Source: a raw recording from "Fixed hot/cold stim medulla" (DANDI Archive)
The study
The authors image live larval zebrafish by two-photon microscopy while the water flowing past them is warmed and cooled, to ask how medulla neurons represent hot and cold. Planes are recorded one after another, each during its own run of the same sequence of about 18 min.

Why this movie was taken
It is one plane (index 6) of fish 71, 6 days old, nac -/-; Elavl3-H2B:GCaMP6s, one recording of many and not chosen for what it shows. The indicator is in neuronal nuclei: each small spot is a nucleus, brighter when its neuron is active. One grey panel, 0-1068 s, 171 frames, each a 6.3 s average, so faster changes are blurred. Pixels 0.893 µm. Aimed at the medulla; neighbouring regions may be included. Approximate temperatures: about 25.8 °C at first; cooling from 41 s to 22.3 at 83 s; warming in steps (93-116, 149-177, 210-233 s) to 32.4; cooling 314-508 s to 20.4; warming 508-559 s to 24.5 and 637-669 s to 30.0, drifting to 31.2 by 741 s; cooling 741-828 s to 26.8 and 897-941 s to 21.4; warming 983-1017 s to 26.3. Light smoothing, fixed contrast, no motion or bleaching correction; focus may drift, fine speckle is photon noise, and the picture may be rotated or mirrored.

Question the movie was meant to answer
Do nuclei in this plane change brightness as the water warms and cools, and if so which ones and when?

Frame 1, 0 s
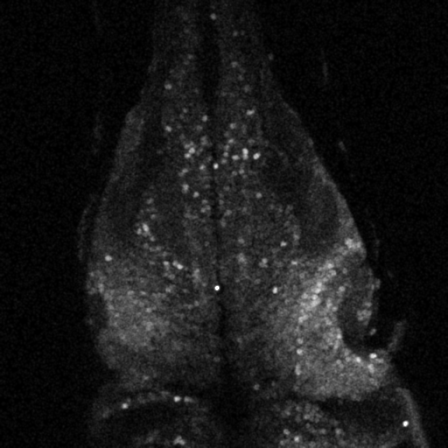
This is the hindbrain of a living larva, narrowing through the medulla toward the spinal cord and broadening rostrally toward what are probably the cerebellum and, at the frame edge, the midbrain. From other work in larval zebrafish, trigeminal and other somatosensory neurons detect skin temperature and send axons into the hindbrain, where circuits extract temperature level and rate of change and pass them to premotor neurons that adjust swimming. The experiment asks which medullary neurons follow warming, cooling or both. Their spikes admit calcium, which reaches the nucleus and brightens H2B:GCaMP6s; the nuclear signal decays over seconds, so it reports sustained drive better than single spikes.

At about 25.8 °C, before any temperature change, scattered medullary nuclei stand out beside the midline on both sides, most densely in a paired caudal group, with others farther lateral and rostral. Darker lateral zones are probably neuropil and tracts, where a nuclear indicator leaves axons and dendrites unlabelled. Densely packed rostrolateral nuclei, perhaps cerebellar granule cells, form a brighter mass, stronger on one side, possibly because the plane is tilted. Bright nuclei may be tonically active or simply express more indicator; this single frame gives only the baseline against which thermal responses can be judged.

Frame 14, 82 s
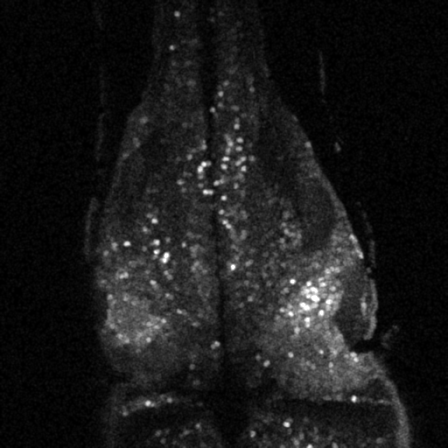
As the water cools to about 22 °C, a subset of hindbrain neurons becomes more active. Most strikingly, many nuclei in the rostrolateral mass on the stronger side, dim or only modestly bright earlier in the cooling, stand out together by 82 s. A few in the opposite mass and a small lateral medullary group on that side also brighten, while nuclei along the midline rise more gradually and one beside it switches on by 69 s and stays bright. Many neighbours barely change, so this is selective recruitment.

The late surge suggests neurons driven by accumulated cooling or a low temperature level, slowed by nuclear calcium. A swimming bout or arousal could equally recruit cerebellar granule cells, if that is what they are, so later coolings must separate these.

The first frame is a poor baseline: the tissue shifted by 13 s, bringing different nuclei into focus, so the 13–38 s frames serve better. The caudal medullary group was already bright then, so much of its signal precedes cooling.

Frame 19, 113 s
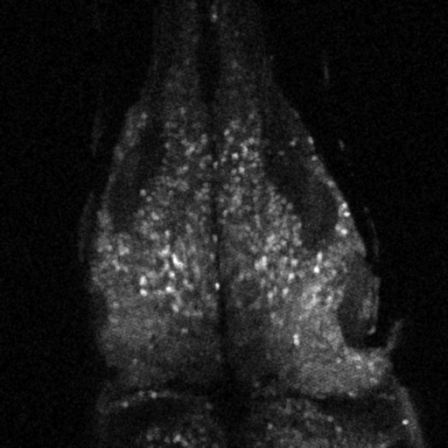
The rostrolateral neurons lose their drive as warming begins. Their nuclei are still bright at 88 s, on the brief cold plateau near 22.4 °C, then fall to about three quarters of their 82 s contrast by 94 s, when warming has barely begun, and to under half by 101 s; the opposite mass fades too. Nearly all the same nuclei and the caudal midline pattern remain recognisable, so focus loss is an unlikely main cause. Fading while the water is still only 22-23 °C weakens the earlier idea that these cells report low temperature level. A preference for falling over rising temperature fits better, with the tail set by slow calcium and indicator decay; a brief motor or arousal event remains possible. The neuron beside the midline holds its signal longer, to 94 s, then weakens by 101 s, so cells differ in persistence.

The many medullary nuclei that appear at 113 s cannot be read as warming responses. The plane starts changing by 107 s and then jumps: neuropil outlines change, earlier nuclei vanish and some nuclei are smeared. Overall medullary brightness also rises by about a third, so calcium entry may already contribute. The larva may have tried to swim, or warming may have shifted the preparation.

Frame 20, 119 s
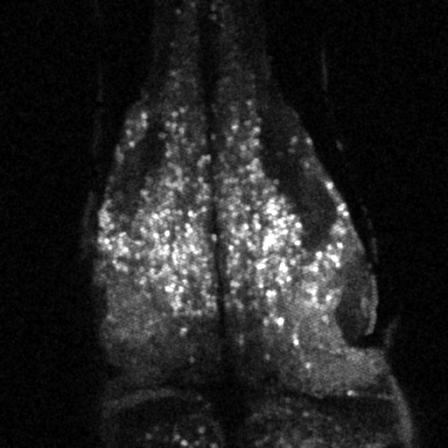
Hindbrain neurons on both sides of the midline now appear broadly active. Within one 6 s average, nuclei brighten from the medial columns out to the lateral edges, most strongly in the middle and rostral medulla, with compact clusters brightest on one side. The tissue toward the spinal cord and the hazy rostrolateral mass change much less, so this is not a uniform rise in light.

The plane is still moving, however: the nuclei smeared at 113 s are now sharp, and the bright spot on the midline has gone. Newly focused nuclei must account for part of the gain, although the main neuropil outlines are similar in both frames, so real calcium entry probably contributes.

Such widespread, bilateral recruitment just after the jolt fits a struggle or arousal, with nuclear calcium lagging the movement. The first warming step has also just ended, so heat could drive these cells directly or provoke the movement. Decay within tens of seconds in a stable plane would favour activity; lasting brightness would leave focus change or sustained thermal drive.

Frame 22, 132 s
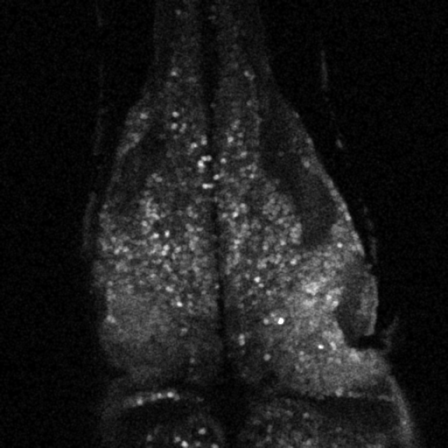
Neurons on both sides of the medulla are clearing the calcium of their broad surge. They stay bright through 126 s, when still more nuclei stand out in the medial columns and caudally; by 132 s most of the same nuclei can still be recognised, but at about 40% of their 126 s contrast. A fall this quick is within reach of a nuclear indicator: nuclear-localised GCaMP3 in cultured neurons decays with a half-time of about 2 s after a short train of spikes (PMC4244806), although GCaMP6s is slower. No heating step is running, so the fall does not follow a temperature change, and a struggle or arousal burst that has ended explains it better than sustained warm drive.

The tissue is also moving. The lateral neuropil on one side changes outline, nuclei appear along the midbrain border and a tight midline group stands out in the caudal medulla, so some cells have entered or left the plane.

The rostrolateral mass on the stronger side regains its haze and some resolvable nuclei as the medulla dims, which rules out a general loss of light and is probably tissue settling back. Recruitment by warmth would need to persist in this plane.

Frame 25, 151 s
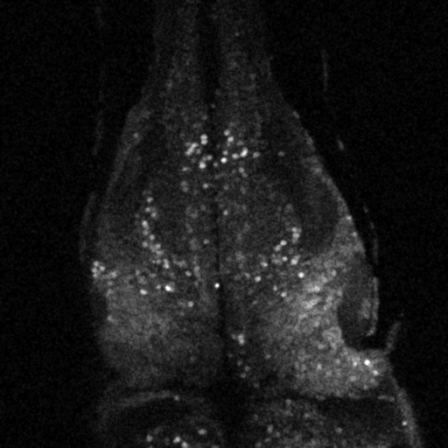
The broad medullary surge is over: by 138 s medullary brightness has fallen back close to its level before the surge, and the sparse pattern of bright neurons resembles the one at 107 s. Calcium clearance and the tissue settling back both contribute. The paired caudal group beside the midline and the midline spot lost at 119 s return together, while nuclei forming matching curved rows border dim central tissue on both sides.

Most of these neurons then hold their brightness through 151 s, with the water steady near 25.2 °C. This fits ongoing firing, a lingering trace of the surge or high indicator expression. A small cluster at the lateral medullary edge on the weaker side sharpens by 144 s, before the second warming begins at 149 s, so heat from that step cannot have triggered it; residual settling could. By 151 s, a few nuclei in the far rostral corner of the stronger mass and beside the rostral midline brighten locally. These may be early warming responses, but only if they persist or grow.

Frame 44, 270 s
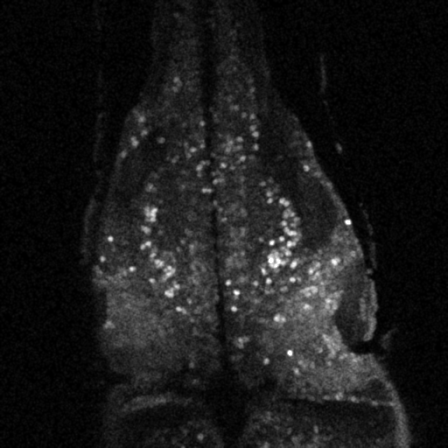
Neurons in the curved medullary row on the stronger side are recruited by warming, the best heat candidates so far. The same nuclei, present at about half strength at 145 s, brighten by 163-170 s as the second step carries the water past about 27 °C, and stay bright through 214 s near 29 °C; the opposite row changes less. The paired caudal group does the reverse: its nuclei, still in place, fall to about half their contrast by 163 s and stay low at 195 s, as expected if heat suppresses them. Opposite changes in one plane argue against simple dimming or brightening by drift.

The plane still drifts: the lateral-edge cluster on the weaker side disappears and the small rostral paramedian group shifts. By 251 s both groups are back, with the midline spot, and several nuclei in and rostral to the row are brighter than at 151 s. The rostral-corner nuclei I flagged fade before the second step ends; several shine there at 226-251 s, around the third step, but the tissue is shifting then, so their link to heat is unproven.

By 270 s, with heating finished, the midline spot is gone and caudolateral nuclei appear as neuropil outlines change. This is mainly another displacement, so the dense row cluster cannot be credited to heat.

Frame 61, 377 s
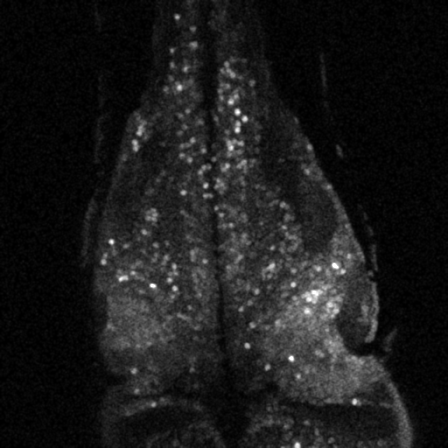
Cooling from 314 s is accompanied by a shift in which hindbrain neurons are active. The curved medullary rows on both sides, still conspicuous at 333-339 s, thin by 358 s and are faint by 377 s, consistent with neurons losing warm drive. The dense cluster at the rostral end of the stronger row starts dimming by 308 s, before cooling, so adaptation or recovery from a movement may contribute.

Meanwhile, nuclei in the caudal medulla beside the midline, in the columns running toward the spinal cord, brighten in place from 358 s and about double by 377 s, while the water is still falling from warm levels. This fits activation by cooling or release from heat suppression. By 377 s a cluster in the stronger rostrolateral mass also lights up, as it did in the first cooling. The water is then near 27 °C, warmer than the steady 25 °C at 132-151 s when that mass was quiet, so falling temperature explains its return better than absolute cold.

The lateral-edge nuclei and the isolated rostral nucleus remain, and most caudal nuclei can be followed, arguing against a large jump, but slight rostral displacement and new nuclei mean that depth drift could still produce part of this exchange.

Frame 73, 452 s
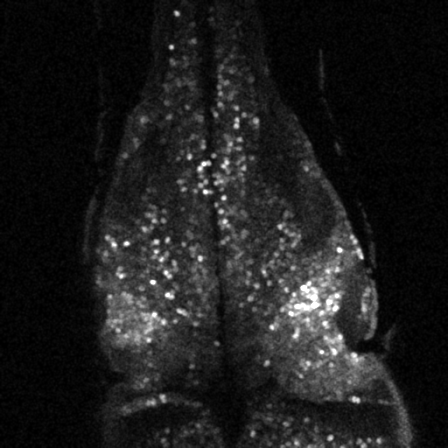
Continued cooling brings sustained activity to neurons of the rostrolateral mass, which are probably cerebellar granule cells. On the stronger side, nuclei already lit at 377 s brighten and are joined by neighbours through 402 s, while the lateral-edge landmarks still hold, so this early growth is probably real calcium entry. The response then persists and spreads rostrally to 452 s, and the opposite mass follows from about 396-415 s. A build-up lasting over 75 s, again during cooling and including many nuclei that were bright at 82 s, weakens the brief motor or arousal explanation. Falling temperature fits better, though accumulated cold could contribute; the end of cooling at 508 s will help separate them.

The caudal columns toward the spinal cord behave differently: they peak near 390-396 s and weaken by 452 s to under half, although the water is still cooling, more slowly from 426 s. They may follow the fast fall from warmth rather than cold itself.

Around 415 s the curved medullary rows brighten on both sides, then partly fade by 427 s. A struggle or a momentary depth shift could explain this. A midline group in the caudal medulla brightens by 402 s, before the lateral-edge cluster and isolated rostral nucleus fade, so cold may drive it; its appearance during the 132 s displacement keeps that uncertain.

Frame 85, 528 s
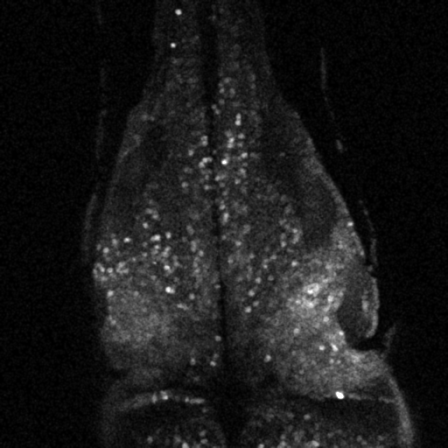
The rostrolateral neurons stay active through the last phase of cooling, then lose drive around the switch to warming. On the stronger side many nuclei remain bright through 503 s. They are slightly weaker at 515 s, just after warming began, and by 528 s only a few stand out from the haze; the opposite mass also loses its distinct nuclei. The water is then probably near 22 °C, colder than when they first lit up at 377 s. As after the first cooling, this favours falling temperature over absolute cold, although warming might actively inhibit them.

At 515 s, nuclei brighten across the caudal medulla and in a band on the weaker side, then fade by 528 s. A pair of bright nuclei beside that band holds its place through 515 s, so some of this may be a real transient, from warming onset or a struggle. By 528 s that pair is faint, the lateral-edge pattern has changed and a bright spot appears at the midbrain border, so a depth shift probably exaggerates both declines.

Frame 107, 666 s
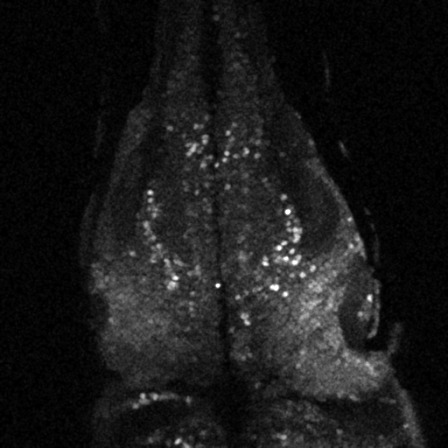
Neurons of the curved medullary rows are recruited again during warming, which strengthens their case as heat-responsive cells. On the stronger side the same nuclei stand at about a third of their 666 s contrast at 622 s and half at 641 s, just after the second step begins, then jump by 647 s as the water passes about 27 °C; by 666 s, near 30 °C, many shine and the opposite row rises less. The same asymmetry and timing appeared during the 149-177 s step. The midline spot has held since before 553 s, so no large jump explains this, although a new paramedian pair and altered rostral nuclei at 666 s suggest a small depth shift.

The rows are not driven by heating alone. They stay weak at 572 s, after the first step, then flare bilaterally at 591-597 s, while the water drifts up only slowly near 25 °C, and largely fade by 609 s, perhaps through a struggle or a brief focus change.

The caudal paired group dims as the rows brighten: its nuclei keep their places but drop to a little over half their contrast by 653 s, recovering only partly by 666 s. This repeats the drop of the 149 s step and supports heat suppression. The rostrolateral mass stays largely without distinct bright nuclei throughout warming, consistent with its preference for cooling.

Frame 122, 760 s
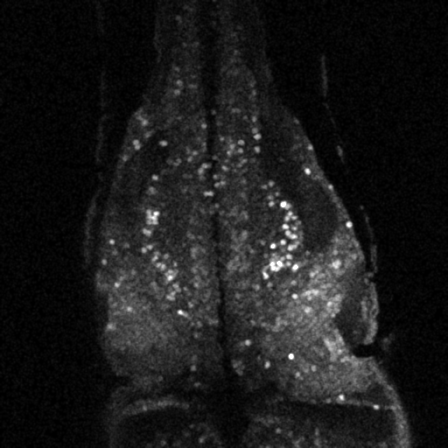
Neurons in the curved medullary rows stay active while the water remains near 30-31 °C, as expected if warmth itself drives them as well as its onset. On the stronger side, recognisable nuclei stay bright from 666 to 729 s, about a minute after heating ended, with the midline spot still in place. After the milder step to 24.5 °C the rows were weak, then flared and faded, so a warm threshold is possible. High indicator expression could still explain some of the constant brightness.

A paramedian nucleus on the weaker side shines at 697-716 s, then fades without any matching temperature step. Meanwhile the paramedian pair seen at 666 s disappears, so slow depth drift may contribute.

By 741 s the midline spot is gone and the caudal group is rearranged; by 760 s new lateral-edge nuclei confirm a larger displacement. The rows' brightness early in cooling, the newly bright caudal cells and the few sharper nuclei in the stronger rostrolateral mass therefore cannot yet be read as cooling responses.

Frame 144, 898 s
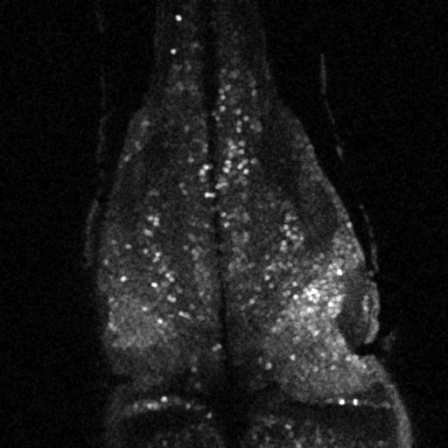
The curved medullary rows lose drive as the water cools from its warmest level, the decline expected of warmth-activated neurons. On the stronger side, recognisable nuclei weaken unevenly from 760 to 854 s, to about half their contrast. The rostral end briefly recovers at 873 s and weakens again by 898 s, with no matching temperature step. Lateral-edge nuclei fade and midbrain-border nuclei appear late, so depth drift probably exaggerates that last loss.

Meanwhile caudal medullary neurons beside the midline, mainly in the stronger side's column toward the spinal cord, brighten from about 779 s to 829 s and then partly fade by 898 s, when cooling has slowed. They hold their places from 779 s, and many appear to be the same neurons that brightened in the 314 s cooling, which supports a real response to falling temperature or release from heat suppression.

The rostrolateral mass gains a few nuclei by 829 s but strengthens mainly from about 886 s, on both sides, as water near 25 °C is still drifting down from 26.8. This fits falling temperature once the water is cool. The steady 25 °C at 132-151 s left it quiet, so level alone does not explain it, and the fast fall from 31 to 27 °C drove it only weakly, so rate alone does not either.

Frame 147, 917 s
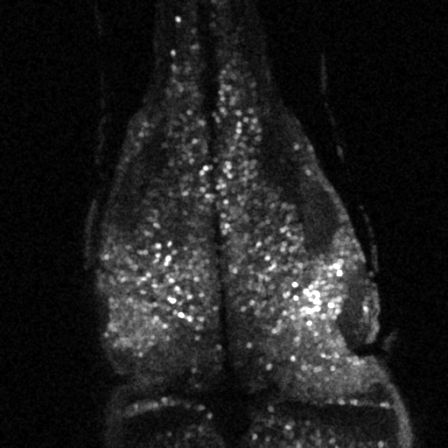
Hindbrain neurons on both sides become broadly active about 20 s into the faster final cooling, in an abrupt surge that displacement probably exaggerates. The medulla barely changes through 905 s, and by 911 s only scattered nuclei shift. By 917 s many nuclei shine through the middle and rostral medulla, including neurons between the curved rows and the midline, and medullary brightness is up by about a quarter.

The caudal group beside the midline and two isolated nuclei toward the spinal cord hold their places, so real calcium entry is likely, perhaps from a cooling-triggered struggle, as suspected at 415 s. However, the lateral neuropil on the stronger side sharpens, and two bright nuclei at the midbrain border fade, so a depth or tilt change has brought other cells into focus. The curved rows' brightening therefore does not count against warm preference.

In the stronger rostrolateral mass, a compact cluster already bright at 898 s stays active. It lit up while the water was drifting slowly down, so the faster cooling from 897 s sustains this activity but did not begin it.

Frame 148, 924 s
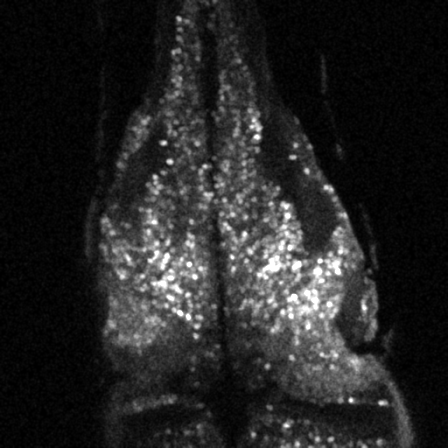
Neurons across both sides of the medulla are still more active midway through the cooling, as in a whole-hindbrain burst rather than selective cold recruitment. Medullary brightness is now up by about three quarters since 911 s. Nuclei crowd brightly along the curved rows, between them and the midline, and into both rostrolateral regions, too broad and sudden a rise for temperature that is falling steadily.

The fish's tissue has also moved: the bright caudal midline group dims, lateral neuropil on the weaker side gains a sharp border, and new nuclei line the lateral edge on the stronger side. Several isolated nuclei are stretched, suggesting motion during this 6 s average. Some of the gain is therefore newly focused cells. A struggle would both shift the plane and raise nuclear calcium, and the pattern closely resembles the surge at 119-126 s, just after a warming step, whose nuclei then dimmed in place. A burst shared by warming and cooling points to movement or arousal rather than temperature preference, and leaves the rows' warm preference untested here.

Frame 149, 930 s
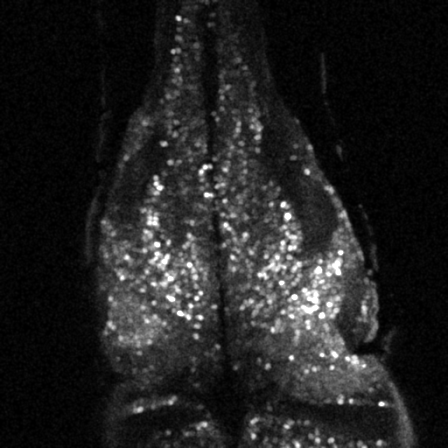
Neurons across the medulla begin to lose calcium while cooling is still running, so the surge at 917-924 s was not a sustained cold response. Nearly all the nuclei of 924 s can be recognised, at a median of about 80% of their contrast, and those between the curved rows and the midline dim most; those that remain bright are compact rather than stretched. Dimming of the same cells fits calcium clearing after a struggle, with the tissue settling at the same time.

Small groups of neurons go the other way. Two tight clusters beside the caudal midline, bright at 898-911 s and dimmed at 924 s, regain about their earlier brightness, so they have probably returned to focus. Compact groups in the curved row on the weaker side also shine. The rows' bright nuclei in cold water complicate a simple warm preference, although they may be the slow tail of the surge or different cells in focus.

The stronger rostrolateral mass keeps its bright cluster, consistent with drive by falling temperature in cool water.

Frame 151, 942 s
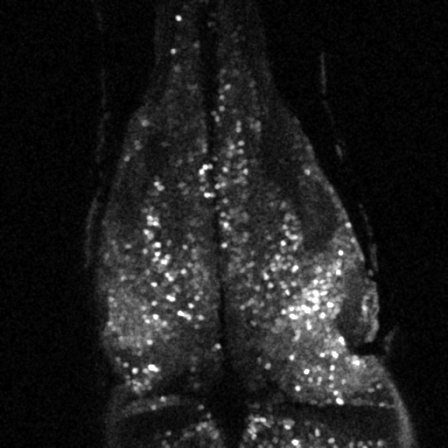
Neurons across the middle and caudal medulla continue to lose activity through the last seconds of the faster cooling, while a smaller set stays bright. The scattered nuclei between the curved rows and the midline fade stepwise through 936 s, as do most of the column toward the spinal cord on the weaker side. The two caudal midline clusters, compact groups in that side's row and two nuclei within that column hold their places. Selective decline around these landmarks supports calcium clearing after a struggle.

Tissue is still drifting, though. Rostral nuclei beside the midbrain border appear by 936 s and persist, several border nuclei vanish and the weaker side's lateral neuropil loses contrast, so the new rostral cells are probably resampled, not cold-recruited.

The rostrolateral clusters stay active to 941 s, and many nuclei on the stronger side are recognisably those of 452 s, in the earlier long cooling. From 941 s the water cools only slowly, from 21.4 °C. If direction of change matters most, the activity should last through that drift and fade once warming begins at 983 s.

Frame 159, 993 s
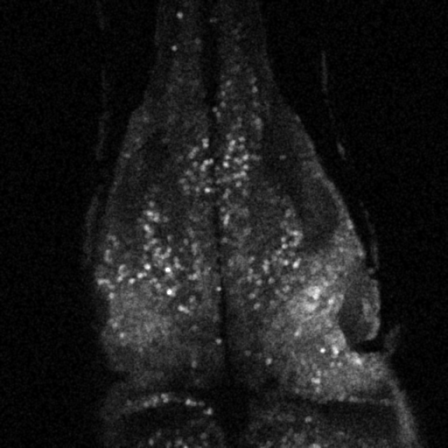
The rostrolateral neurons stay active while the water drifts down to its coldest, then lose drive as soon as it warms. On the stronger side the cluster is as bright at 974-980 s as during the faster cooling, although the water now falls by only about 1 °C in 40 s. By 986 s, just after warming begins, its nuclei are recognisable at about half their contrast, and the opposite mass weakens too; an elongated paramedian group holds its place, so most of this early loss is probably real. The earlier losses at 94 and 515-528 s likewise came with the onset of warming. These cells therefore seem to fire while cool water is falling in temperature and to stop when it rises, through lost drive or inhibition by warming.

Drift limits the later frames. Rostral nuclei near the midbrain border on the weaker side fade by 961-967 s as others appear along that side's lateral edge. By 993 s the tissue has shifted caudally and lost rostral detail, so the cluster's final haze and the newly visible caudal midline nuclei cannot be credited to warming. The curved rows show no clear recruitment yet.

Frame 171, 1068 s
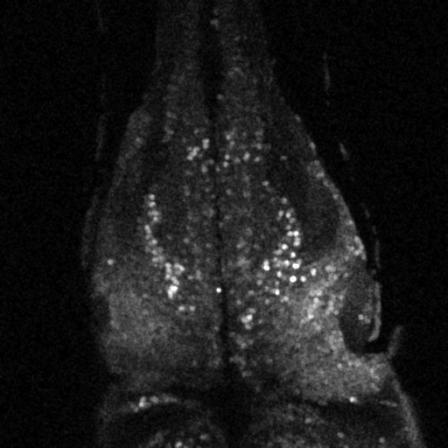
Neurons of the curved medullary rows become active again after the last warming, on both sides this time. The rows are still weak at 1018 s, when heating has just ended, but by 1024-1030 s many of their nuclei shine. They stay conspicuous to 1068 s, dipping somewhat at 1055 s. The midline spot holds its place from 1005 s and the row nuclei can be matched before and after, so real calcium entry is likely. Onset near 26.5 °C is close to the roughly 27 °C reached when the rows rose at 163 and 647 s, and they were weak at 572-635 s in water no warmer than about 25.8 °C. A modest warm threshold near 26-27 °C, with some lag, therefore fits all three rises; slow integration of warming or rebound after cold remains possible here. The 591-597 s flare near 25 °C does not fit and was probably a different event.

The paired caudal group stays in place but falls to under half its contrast by 1037 s, briefly recovers near 1049 s and is low again at 1068 s, again mostly opposite to the rows.

Small depth shifts still contribute: a bright nucleus in the stronger side's row is lost after 1043 s, and rostral paramedian clusters alternate between sides. The stronger rostrolateral mass stays mostly hazy, consistent with its activity being limited to cooling.

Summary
In zebrafish larvae, other work shows that sensory neurons carry skin temperature into the hindbrain, where circuits extract its level and rate of change to adjust swimming. Here, nuclear calcium reports the sustained part of that activity, mixed with tissue displacement.

Rostrolateral neurons, probably cerebellar granule cells, became active in each cooling: by 82 s, from 377 to 515 s, and strongly from about 886 to 980 s. They stayed active while the water only drifted down, and faded within about 10-20 s of each warming (94-101, 515-528 and 986-993 s).

Neurons of the curved medullary rows rose when the water was warmed past about 26-27 °C (163, 647 and 1024 s), stayed bright to 729 s near 30-31 °C, and weakened with cooling by 377 s and from 760 to 854 s. A paired caudal group dimmed by about half as the rows rose. Caudal columns toward the spinal cord brightened as warm water cooled (358-396 and 779-829 s), then partly faded as cooling continued more slowly.

Broad surges at 113-126 and 917-924 s, one after warming and one during cooling, came with displacement but were also real calcium: the same nuclei then dimmed in place. They fit movement or arousal, not thermal recruitment.

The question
Yes, for groups of nuclei, with displacement as the main caution. The best warming evidence is in the stronger side's row, where nearly all tracked nuclei could be matched across 145-239, 622-729 and 1012-1068 s, always brighter when warm. The opposite change in the paired caudal group argues against drift as the whole cause. Flares at 415 and 591-597 s do not match warming.

The best cooling evidence is the rostrolateral mass, chiefly on the stronger side: many nuclei of 82 s can be matched at 452 s, and those of 452 s at 936 s. Two other planes of this fish show the same activity in the same phases. Many caudal column nuclei also recur in both long coolings, but respond weakly in the first short one.

The plane itself changes after several temperature reversals, including 94-113, 528-534, 741-748 and 986-999 s, so different cells are often sampled in warm and cold, and amplitudes are less secure than timing.

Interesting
1. The rows rise near the same 26-27 °C in three warmings, with milder water near 25 °C insufficient. They may signal warmth above a set point, with lag, though the 591 s flare suggests arousal or motor input too. Confidence is moderate. Step to plateaus between 24 and 30 °C in random order while recording tail motor output.

2. Rostrolateral neurons are active near 22 °C when the water is cooling but quiet near 22 °C when it is warming, and the fall from 31 to 27 °C drives them little. They may combine falling temperature with a cool range, or be inhibited by warming. Confidence is moderate to high for the pattern, low for the mechanism. Hold the water constant at 20-22 °C for minutes, and label granule cells and inhibitory neurons.

3. The surges resemble a whole-hindbrain burst in another plane of this fish at 584-597 s, on a slow drift near 25 °C, while many plane shifts follow temperature reversals here and in other recordings, including another fish. Surges may be struggles, and shifts partly thermal movement of the preparation. Confidence is high that both occur, low to moderate for causes. Compare paralysed fish, unparalysed fish and embedded beads under the same flow, with volumetric imaging.

